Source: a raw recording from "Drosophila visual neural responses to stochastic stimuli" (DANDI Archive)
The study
The authors alter ion channel expression in single cell types of the fruit fly motion-detection circuit and ask how the timing of each input sets the speed tuning of motion detection. Direction-selective T4 cells (light edges) receive excitation from Mi1 and Tm3 and inhibition from Mi4 and the amacrine cell CT1.

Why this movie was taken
It is one of many recordings, collected to compare visual responses of a cell type when a channel is reduced or overexpressed; nobody chose it for what it shows. A living female Drosophila carries RNAi against the potassium channel slowpoke in Mi1 (Mi1_GC6f_sloRNAi). Mi1 neurons in the optic lobe express GCaMP6f (brighter when calcium rises), imaged by two-photon at 930 nm. One fluorescence panel, 195 frames covering 0 to 59.69 s, about 0.31 s apart, each the average of 4 raw frames, so faster changes are blurred. The 13 Hz rate is as stated; a header says 3 Hz, taken to be an error. The clip is an excerpt from a longer recording. Visual stimuli were used, but which and when is not stored. Stripes or uniform flicker are probably stray stimulus light. Frames appear already motion-corrected (black margins or jumps possible); light smoothing, fixed contrast, no bleaching correction. Scale and orientation not recorded.

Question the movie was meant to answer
Does calcium in these Mi1 neurons change over time during the visual-stimulus session, and if so where, when and how strongly?

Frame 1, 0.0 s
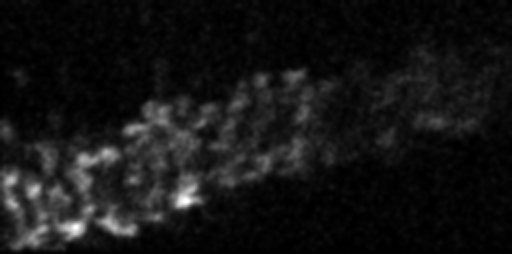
Mi1 neurons repeat once per column across the medulla of the fly's optic lobe, each sending a neurite down through the layers and branching at set depths. From other work, activating L1 lowers Mi1 calcium (PMC6079023), so a light increment, which hyperpolarises the glutamatergic L1, relieves Mi1 of inhibition. This is not a single-synapse switch: Mi1 keeps its light-on response after losing its own glutamate-gated chloride channel, and GABA receptors contribute, especially to the sustained part (PMC6845231). Mi1 depolarises, calcium enters, and its cholinergic terminals in layer M10 excite T4 dendrites. Here RNAi targets slowpoke, the calcium-activated BK channel whose potassium current normally helps repolarise the membrane. Losing it could prolong or enlarge Mi1 responses, though compensation by other channels is possible, and this fly alone, without a control, cannot settle that.

The Mi1 arbors form a slanting band of neuropil, with bright swellings concentrated along its two margins and thinner, dimmer processes between them, as expected if the plane cuts columns lengthwise between two branching layers. Which layers these are, and which margin faces T4, the frame does not say. GCaMP6f is brightest in a few swellings along one margin and at one end of the band, and fades toward the other end. That pattern may reflect baseline calcium, but uneven expression, arbor density or the tilt of the optical plane would produce it too. This frame is therefore a starting level; only changes within the same swellings will reveal activity.

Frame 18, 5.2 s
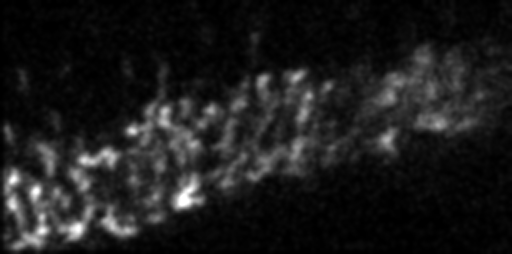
Mi1 calcium is rising and falling repeatedly along the whole band, most strongly in the columns at the dim end. There GCaMP6f brightens by 0.9 s, sinks almost to background from 2.5 to 3.1 s, more than triples at 3.4 s, dips at 4.3 s and is strongest at 5.2 s. Swellings on both margins and the processes between them rise together, so calcium probably changes along much of each column's arbor, as expected if depolarisation spreads through it. Falls within about a second suit GCaMP6f.

The same dip and recovery reach the bright half in smaller proportion: the large swelling there loses about a quarter of its signal by 2.5 to 3.1 s and regains half as much again at 3.4 s, and arbors nearer the bright end regain a quarter. A second slowpoke-RNAi fly, recorded at the same point of its session, dips and recovers at the same moment, so a shared visual stimulus is a better explanation than movement of this tissue. A light decrement and increment reaching much of the visual field, acting on Mi1 partly through L1, would fit; why the dim end responds with a larger proportional change is unknown. Stray light in the tissue-free background flickers far too weakly to produce these changes. The initial dimness of the dim end therefore partly reflected low calcium at that moment.

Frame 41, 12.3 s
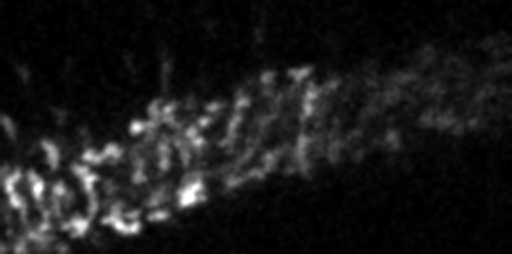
Mi1 calcium at the dim end of the band moves from its high at 5.2 s into a lower phase, interrupted by brief returns. GCaMP6f in the outermost arbors is still raised at 6.5 s, weak at 8.3 s, up again at 8.6 s and low at 9.5 s. At 10.2 s it roughly doubles in the outermost and border arbors, while the large swelling in the middle brightens by more than half and bright-end arbors by about a quarter, before the dim end settles low again by 11.1 to 12.3 s. A second slowpoke-RNAi fly brightens abruptly at the same session time, so this brief rise is probably a response to a shared stimulus, such as a light increment, rather than movement.

The middle columns next to the dim end stay high through 10.2 s and fall only slightly afterwards, which argues against general bleaching. Calcium there outlasts the high phase of the outermost columns.

At the bright end, arbors dim by about a fifth until 9.2 s and regain their signal by 12.3 s, a slow change roughly opposite to the border columns. Their outlines also alter slightly, so tissue shift contributes, but the change may be real calcium. Faster fluctuations may go unseen here, so this decline cannot measure how BK loss affects Mi1 repolarisation.

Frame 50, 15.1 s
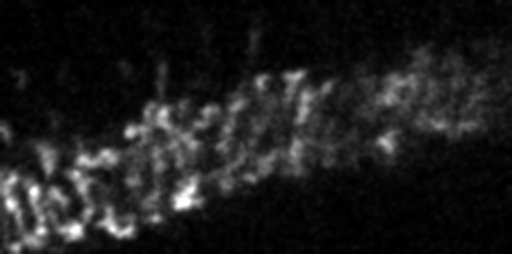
Mi1 calcium at the dim end of the band reaches its low and then recovers, so the decline noted earlier was one phase of a continuing fluctuation rather than bleaching. GCaMP6f there sinks almost to background at 12.9 s and stays low, with small flickers, to 14.8 s. It then jumps by 15.1 s on both margins and in the processes between, more than doubling within about 0.3 s, including one compact swelling at the border with the middle columns.

The low at 12.9 s is shared: the large swelling in the middle loses about a quarter of its signal and bright-end arbors about an eighth. The tissue blurs in that frame, but a second slowpoke-RNAi fly dips at the same session time, so lower calcium across the band is likely. The rise at 15.1 s is graded along the band: the middle columns next to the dim end gain about half, those farther in about a third, and bright-end arbors only about a tenth. The second fly shows no such jump, so this rise depends on something not shared by both recordings, perhaps a stimulus feature at one part of the visual field.

A light increment reaching these columns' part of the visual field and relieving their inhibition is a plausible cause, though spontaneous activity is possible.

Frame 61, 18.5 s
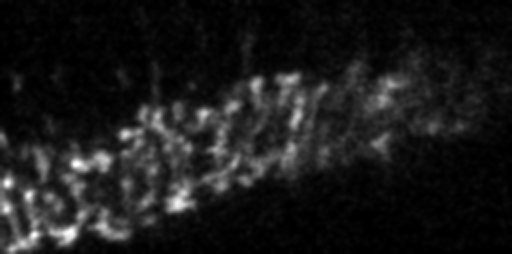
Mi1 calcium at the dim end of the band peaks and then separates by column: the outermost arbors fall while the border arbors hold much of their signal. GCaMP6f is strongest from about 15.4 to 16.3 s everywhere at this end. At 16.6 s it drops by about a third in outermost and border arbors alike. Both then partly recover at 17.2 s, after which the outermost arbors sink to less than half their peak by 18.2 to 18.5 s, with the far edge lowest. At 18.5 s the border arbors still keep about four fifths of their peak on one margin, and the compact swelling on the other margin about three fifths.

The drop at 16.6 s is smaller in the middle columns, which then stay near their peak to 18.5 s, arguing against a focus change or bleaching. A sideways tissue shift at 18.5 s makes only the last part of the outermost fall less certain, and explains altered swellings toward the bright end.

Probably drive waned first for the outermost columns, so inhibition returned there first. The slow tail outlasts GCaMP6f's usual sub-second decay, suggesting that calcium itself fell gradually. Slower repolarisation without BK could contribute, but so could a gradually changing stimulus, and the difference between neighbouring columns of the same genotype favours the stimulus.

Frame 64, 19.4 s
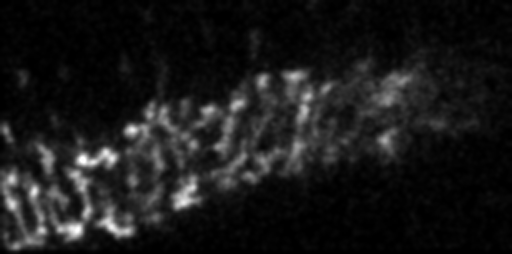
Mi1 calcium is low in the outermost arbors while the border columns stay raised, with no new rise in either. GCaMP6f in the outermost arbors stays faint from 18.5 to 19.4 s. The border swellings remain bright on both margins, dipping slightly at 18.8 s and recovering, which is no more than frame-to-frame variation, and the middle columns beside them hold nearly steady. Neighbouring Mi1 neurons are therefore in different states, the outermost probably held down by returning inhibition and the border columns still driven. This could equally be spontaneous activity.

At the bright end, a Mi1 process linking swellings on the two margins becomes continuous at 19.4 s, and neighbouring neurites sharpen with it after a softer view at 19.1 s. The whole tissue shifts slightly at the same time, so these arbors are most likely coming into better focus. Their sharper swellings therefore do not show a calcium rise; summed over the arbors there, the signal is flat or slightly lower.

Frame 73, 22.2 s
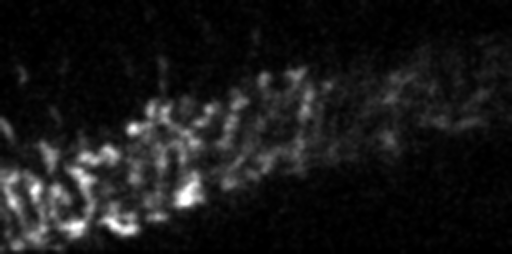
Mi1 calcium falls in the border columns and the middle columns beside them, while it rises in the bright half of the band. GCaMP6f in the border swellings, still clear at 19.7 s, drops by about a third on both margins at 20.0 s and stays low. The middle columns next to them lose about a third between 19.4 and 22.2 s, mostly by 20.3 s, so the low phase now reaches well beyond the dim end. The outermost arbors stay faint, with only small flickers that do not amount to a recovery.

Toward the bright end, the large swelling on one margin and the cluster beside it brighten by 20.3 to 20.6 s, are about a third above their 19.4 to 20.0 s level by 21.5 to 22.2 s, and the neighbouring bright-end arbors gain about a tenth. A swelling pair on the opposite margin dims slightly. Because several arbors in the bright half gain together while their outlines change little, rising calcium is likelier than focus alone, though tissue shift contributes.

The two halves therefore move in opposite directions. One possibility is that stimulation of one region inhibits its neighbours through a receptive-field surround, and that this is now lifting; a stimulus that brightens one region as another darkens would look the same.

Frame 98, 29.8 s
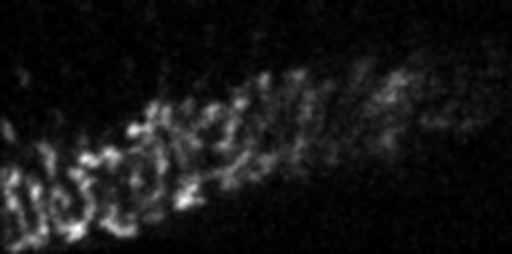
Mi1 calcium at the dim end of the band passes through another rise and fall, with the outermost and border columns following different courses. GCaMP6f in the outermost arbors stays modest from 22.2 to 24.6 s, strengthens by 25.8 s, is clearly weaker by 27.4 s and is near background at 28.6 s. The border swellings more than double on both margins by 25.8 s, remain bright at 27.4 and 28.0 s and drop by about a third at 28.3 s. The middle columns nearest the border follow more weakly and latest, peaking near 28.0 s. The order, from the outer edge through the border to the middle, fits drive reaching or leaving neighbouring columns at slightly different times, though tissue tilt could contribute. At 29.8 s the border arbors are brighter again, mainly on one margin.

The bright half follows the opposite course. The large swelling and bright-end arbors hold until about 24.6 s and then lose roughly a quarter to a third by 28.6 s, while the border is high. Part of this is a change in outline, but several arbors across the bright half dim together, so falling calcium is likelier than focus alone. A surround that suppresses Mi1 while its neighbours are stimulated could explain the opposition; the frames do not show the mechanism.

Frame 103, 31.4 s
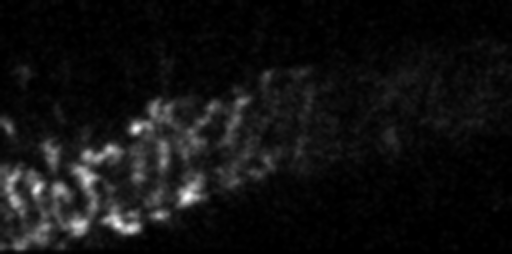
Mi1 calcium at the dim end of the band falls again, and this time the decline reaches clearly into the neighbouring middle columns. GCaMP6f in the border swellings drops stepwise on both margins from 29.8 s, is faint by 30.8 s and nearly at background by 31.4 s. Because the two margins fade together, the one-margin brightening at 29.8 s now looks more like part of a real calcium event. The adjacent middle columns lose nearly half their signal over the same interval, including their swellings and the processes between; those farther in lose about a third.

The large swelling and arbors toward the bright end also dip, by up to a third at 30.8 s, and rebound at 31.1 s. A second slowpoke-RNAi fly dips and rebounds at the same session times, so this brief event is probably a shared stimulus response, superimposed on the slower fall of the dim and middle columns, which do not recover by 31.4 s. Bleaching is therefore unlikely.

Inhibition is probably returning across more columns than before, most strongly near the dim end. The roughly one-second fall is close enough to GCaMP6f's own decay that it cannot reveal slowed repolarisation from BK loss.

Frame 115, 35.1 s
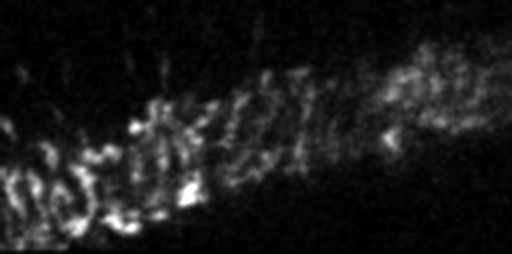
Mi1 calcium at the dim end of the band makes two weak, brief rises and then one strong, abrupt rise. GCaMP6f in the outermost arbors lifts modestly at 32.0 s and sinks by 32.6 s. It returns weakly at 33.8 s, mainly in the outermost arbors, and is near background again at 34.5 s. By 35.1 s both margins, the processes between them and the compact swelling at the border are all bright, at more than five times their 34.5 s level, so calcium probably rose along whole arbors within about 0.6 s.

The rest of the band joins each event in smaller proportion. The large swelling toward the bright half lifts at 32.0 and 33.8 s and gains about two thirds by 35.1 s; the adjacent middle columns more than double from their 34.5 s low; bright-end arbors gain at most about a seventh. A second slowpoke-RNAi fly also brightens at about 32.0 s and again near 35.1 s. Thin neurites outside the band sharpen too, so a small focus shift may add to the last rise, but the gradient along the band and the agreement between flies favour real activity.

Probably a light increment relieved inhibition across many columns, most effectively here. So fast an onset says little about BK loss, which should mainly affect repolarisation.

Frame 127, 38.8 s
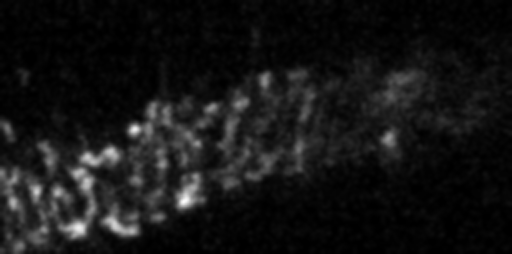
Mi1 calcium at the dim end of the band holds its peak briefly, then falls, with the outermost columns leading. GCaMP6f there stays high at 35.7 s, and the outermost arbors drop sharply by 36.3 s. The border arbors and compact swelling fade more slowly until 37.5 s, when the outermost arbors are near background. Both margins and the processes between them dim, again fitting a whole-arbor fall, probably as L1 inhibition returns first at the outer edge. A weaker rebound on both margins at 38.2 s is gone in the outermost arbors by 38.8 s; it could be a brief calcium rise, but a slight tissue shift may contribute.

The large swelling in the middle columns dims moderately from 36.9 s, while its neighbours stay fairly steady, so bleaching cannot explain the much larger loss at the dim end. The rapid outermost fall shows no obvious prolongation of calcium, but without stimulus timing or a control it cannot exclude slower repolarisation from BK loss.

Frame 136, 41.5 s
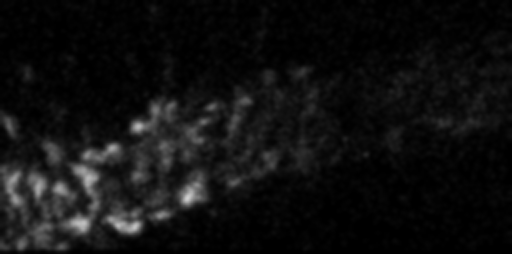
Mi1 calcium in the border columns of the dim end completes its fall, and the decline again extends into the nearest middle columns. GCaMP6f in the compact swelling and the arbors on the opposite margin weakens by 39.4 s, is partly restored at 40.0 s, and is close to background by 40.6 to 41.2 s. The brief return at 40.0 s is shared along the band: the large swelling and bright-end arbors gain about a fifth to a quarter in the same frame. A second slowpoke-RNAi fly brightens at the same session time, so a response to a shared stimulus is likelier than movement or focus.

The adjacent middle columns lose about two thirds of their signal between 38.8 and 41.2 s, on both margins and in their connecting processes, and those farther in about two fifths, while bright-end arbors lose less. That gradient argues against bleaching as the main cause, though blur at 41.5 s makes the final level uncertain. Inhibition is probably returning across this neighbourhood, as around 31 s. The border fall of about two seconds is slower than GCaMP6f's usual decay, but a gradually changing stimulus could explain it as readily as BK loss.

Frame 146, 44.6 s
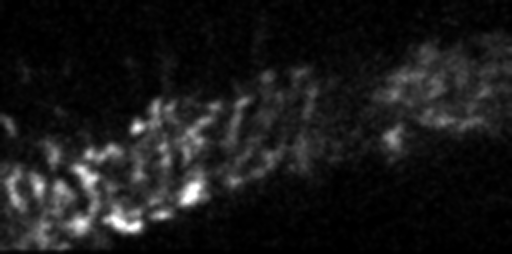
Mi1 calcium at the dim end of the band climbs out of its low phase, and the middle columns rise with it. GCaMP6f in the outermost arbors is near background at 42.2 s, shows only a slight lift through 43.1 s, then strengthens at 44.0 s and is clearly high at 44.6 s on both margins and between them. The compact border swelling lags, still modest at 44.0 s and bright by 44.6 s. The large swelling in the middle builds from 42.5 s and more than doubles by 44.0 to 44.6 s, with gains in the arbors beside it and about a third to a half in nearby bright-end arbors.

The band is dimmest together at 42.2 s and brightens together at 42.5 s. A second slowpoke-RNAi fly makes the same step at 42.5 s and its own strong rise at 44.0 s, so these are probably responses to a shared stimulus rather than movement or focus. The proportional gain is largest at the dim end.

Light drive is probably relieving inhibition across the whole strip of columns, in steps and more gradually than around 35 s. The rise itself says little about BK loss.

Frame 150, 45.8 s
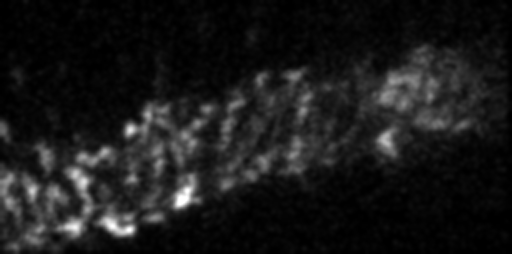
Mi1 calcium at the dim end of the band stays in its high phase, but the strongest signal moves from the outermost arbors toward the border with the middle columns. GCaMP6f dips at 44.9 s in the outermost arbors and the compact border swelling. The swelling is bright again by 45.2 s and remains so at 45.8 s, when the outermost arbors strengthen on the side facing the middle columns and fade at the far edge. The nearest middle columns also gain, from 45.2 s, on the margin in line with the compact swelling and in faint processes between the margins.

The large swelling farther along stays bright without rising further, so a general gain in focus is unlikely. The tissue does drift sideways by 45.8 s, however, and tilt could produce part of this redistribution.

Probably L1 inhibition is now weakest in the border columns and returning at the outer edge, as around 36 s, where the outermost columns also fell first. The sustained border signal could reflect continued light drive as easily as slower repolarisation without BK.

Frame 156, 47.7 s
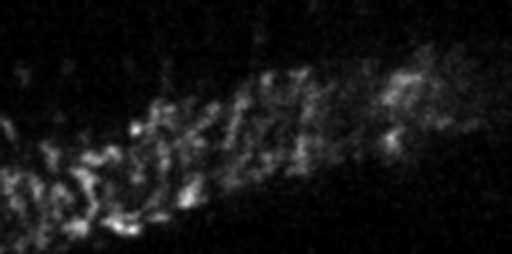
Mi1 calcium at the dim end of the band begins to fall, again from the far edge inward. GCaMP6f in the outermost arbors is still spread across both margins at 46.2 s, weakens by 46.5 to 46.8 s and is much reduced by 47.7 s, most at the far edge. The border arbors and compact swelling dim less and remain clear on both margins. This repeats the order seen around 36 s, which fits inhibition returning first at the outer edge and supports the earlier reading that the signal's shift toward the border was real.

In the middle columns, the large swelling loses about a quarter between 46.2 and 47.7 s. Bright-end arbors at the extreme end of the band also fade steadily, by about a fifth, and do not regain this signal when they sharpen at 47.1 s, so defocus alone cannot explain the losses. This slow fading while the border is high resembles the one around 28 s. The lingering border signal could reflect continuing light drive or slower repolarisation without BK.

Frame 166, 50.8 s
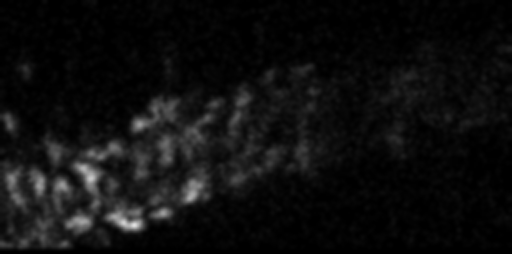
Mi1 calcium in the border columns now follows the outermost columns down, and the nearest middle columns fall at about the same time. GCaMP6f in the border arbors and compact swelling, still clear on both margins at 47.7 s, drops by about a third at 48.0 to 48.3 s, recovers briefly at 48.6 and again at 49.5 s, then fades to near background at 50.8 s. The adjacent middle columns drop with them at 48.0 s and lose about three fifths overall, including their swellings and the long process between the margins; the border loses about four fifths.

The large middle swelling falls until 48.9 s and then brightens by about a third at 49.5 s, and arbors at the extreme bright end end slightly above their 49.2 to 49.8 s low, so bleaching cannot explain the border's loss. The tissue shifts at 50.8 s, so the last step is less certain.

The outermost columns fell before the border, as after 36 s, but border and middle fall together here. Inhibition probably returns nearly at once across these columns. At about three seconds, the border decline is much slower than GCaMP6f's usual decay, so calcium itself probably fell gradually, in steps; waning light drive or slower repolarisation without BK could each explain that.

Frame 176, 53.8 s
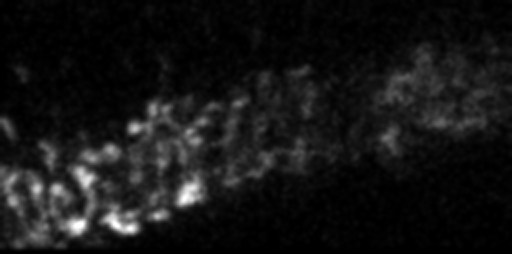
Mi1 calcium at the dim end of the band makes two weak, brief rises, falls again, then climbs abruptly. GCaMP6f there lifts at 51.1 to 51.4 s and wanes at 51.7 s, lifts again at 52.0 s, and lies near background from 52.9 to 53.2 s. By 53.8 s the outermost arbors and the compact border swelling are bright, on both margins and between them, a gain within about 0.6 s as fast as the onset near 35 s but only a little over half as high.

The rest of the band follows in smaller proportion: the large middle swelling loses over two fifths from 52.0 to 52.9 s and doubles by 53.8 s, and bright-end arbors lose and regain about a quarter or more. A second slowpoke-RNAi fly, at the same session times, brightens at 52.0 s, dips at 52.9 s and rises again at 53.5 s. A shared stimulus response is therefore a better explanation than movement or focus.

Probably light fell and then rose over much of the visual field, withdrawing and restoring Mi1 drive. The weak transients are too brief and too close to GCaMP6f's own kinetics to reveal an effect of BK loss.

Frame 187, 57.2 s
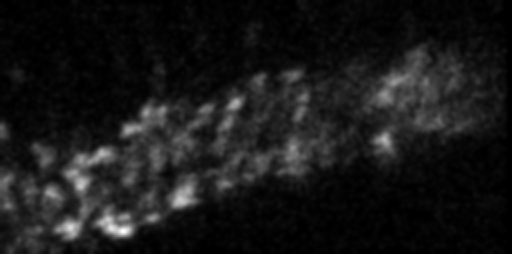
Mi1 calcium at the dim end of the band falls back from its rise at 53.8 s and then climbs to a fuller, more sustained high. GCaMP6f in the outermost arbors and compact border swelling drops by nearly half at 54.2 to 54.5 s, more than doubles by 55.1 s, and then stays well above its 53.8 s level to 57.2 s. The fall at 54.2 to 54.5 s is shared by the middle and, weakly, by bright-end arbors, and a second slowpoke-RNAi fly falls at the same session time, so it is probably the end of a brief stimulus response rather than tilt of the tissue. The rise at 55.1 s is strongest from the dim end to the middle columns and has no counterpart in the second fly, so it is probably a separate event.

From 55.1 s the nearest middle columns gain on both margins and in the processes between, so the rise reaches several neighbouring columns. By 57.2 s the strongest outermost signal lies on the side facing the border, and the compact swelling is still bright, as around 45.8 s.

The large middle swelling weakens from 56.0 s and arbors at the extreme bright end fade by about a third after 55.1 s. The tissue shifts by 57.2 s, but the fading begins earlier, as it did during the border high near 46 s, so falling calcium may contribute. The long high phase could reflect continued light drive or slower repolarisation without BK.

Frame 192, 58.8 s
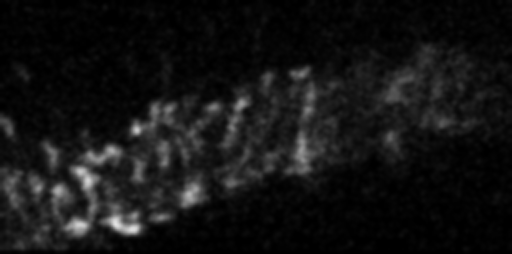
Mi1 calcium at the dim end of the band leaves its high phase, and the outermost and border columns fall almost together. GCaMP6f in the outermost arbors and the compact border swelling is already lower at 57.5 s, clearly weaker by 57.8 s and about half its 57.2 s level by 58.8 s, still above background. The arbors dim on both margins and between them, again suggesting a whole-arbor decline. Only the extreme far edge is ahead, having begun to weaken shortly before 57.2 s, so the outer-first order noted after 36 and 46 s persists here but with a shorter delay. A delay that varies from one fall to the next suits changing stimulus drive and returning inhibition better than a fixed difference in repolarisation between columns.

In the nearest middle columns, a process linking the two margins becomes continuous as neighbouring neurites sharpen, so better focus probably explains its gain. The dim end falls despite this sharpening, which favours a real calcium decline. Its course of roughly 1.5 s cannot separate BK loss from waning light drive and GCaMP6f decay.

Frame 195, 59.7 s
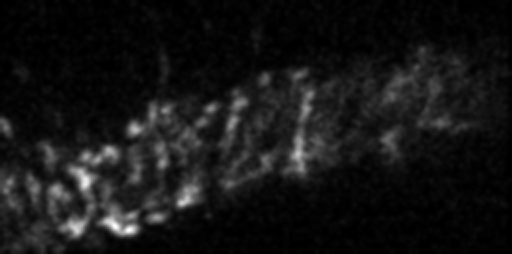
Mi1 calcium at the dim end of the band stays at a low but not minimal level, so the fall from the last high phase appears to have paused. GCaMP6f in the outermost arbors remains weak from 58.8 to 59.7 s. The compact border swelling flickers, dimmer at 59.4 s and crisper at 59.7 s, and the middle and bright-end arbors flicker slightly with it. Movement or focus could do this, but small shared stimulus responses are equally possible. Inhibition is probably only partly restored at the dim end, though the recording stops before showing which way calcium goes next.

Over the minute, then, Mi1 calcium repeatedly rises and falls. Brief fluctuations run along much of the band, largest in proportion at the dim end and smaller toward the bright end, and match those of another fly at the same session time. A slower rise about every 10 s is strong from the dim end into the middle columns, with a weak, nearly opposite change at the extreme bright end. Those extreme bright-end arbors also lost about two fifths of their signal over the minute, unlike their neighbours, so local drift in the optical plane or slow adaptation is likelier than general bleaching. A visual stimulus is the likely cause of the shared fluctuations, but without the stimulus record or a control, any effect of BK loss remains unresolved.

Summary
Mi1 neurons, one per medulla column, carry light-increment signals toward T4. From other work, a light increment quiets L1 and so relieves Mi1 of inhibition, with GABA receptors also shaping the response (PMC6845231); Mi1 depolarises and calcium enters. Here, Mi1 calcium changed in two ways. Brief fluctuations, lasting about a second, ran along much of the band at once, with lows such as 2.5-3.1, 12.9, 30.8, 42.2 and 52.9 s and rises such as 3.4, 10.2, 44.0 and 53.8 s. They were large in proportion at the dim end and small at the bright end. A slower rise recurred about every 10 s, near 5.2, 15.1, 25, 35.1, 45 and 55 s, from the dim end into the middle columns. Both margins and the processes between usually changed together, so calcium probably changed along whole arbors. In each cycle the far edge fell before the border columns, by roughly half a second to two seconds. Arbors at the extreme bright end changed slowly in a nearly opposite phase. Changing light drive and inhibition are the likely cause. Slow falls might reflect BK loss or simply waning drive.

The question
Yes: Mi1 calcium changes over time. Where: along most of the band, in a gradient. In the outermost and border arbors GCaMP6f ranges about sixfold between its usual lows and highs; in the middle columns about twofold to fourfold, increasing toward the dim end; in bright-end arbors by roughly a third or less apart from a slow decline. These ratios are approximate, because the display floor clips the lowest signal and no true baseline is available. When: the brief fluctuations match those of a second slowpoke-RNAi fly recorded at the same point of its session (correlation about 0.6 for the large swelling and bright-end arbors, about 0.5 for the outermost, at one offset of about 0.3 s; no more than about 0.35 at other offsets). Tissue shift and sharpness explain little of this agreement. Faint stray light in the tissue-free background also flickers, and Mi1 brightens up to about 0.3 s after it; that flicker is much too weak to be the tissue signal. The brief changes are therefore probably responses to a shared visual stimulus. The cause of the 10 s rise is less clear, since background light does not follow it. Without the stimulus record or a normal-slowpoke control, no change can be assigned to slowpoke knockdown.

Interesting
1. The slow rise recurs every 10 s (autocorrelation about 0.7 at 10 and 20 s in the border columns). A 10 s rhythm is also clear in two of the three slowpoke-overexpression flies and weaker in the other recordings, so it is unlikely to come from the knockdown. A repeating stimulus block, high for about five seconds at the border, is the simplest explanation. Confidence is high for the spacing and moderate for the cause. Compare with the stimulus log and with darkness.

2. The far edge falls before the border in every cycle, but by a variable delay. A stimulus acting on neighbouring columns at different times would fit; so might differences in adaptation, and tilt could contribute. Confidence is moderate for the order and low for the cause. Map each column's receptive field, flash all columns together, and compare decay times with control RNAi flies.

3. Arbors at the extreme bright end brighten and dim by about 14% around their mean in each 10 s cycle, about three seconds ahead of the border. Their pattern scales in brightness with little change in shape, which favours calcium, perhaps through a suppressive surround. Small tissue movement also carries a 10 s component, however, so confidence is low. Use a calcium-insensitive co-marker, volumetric imaging and local versus full-field flashes.

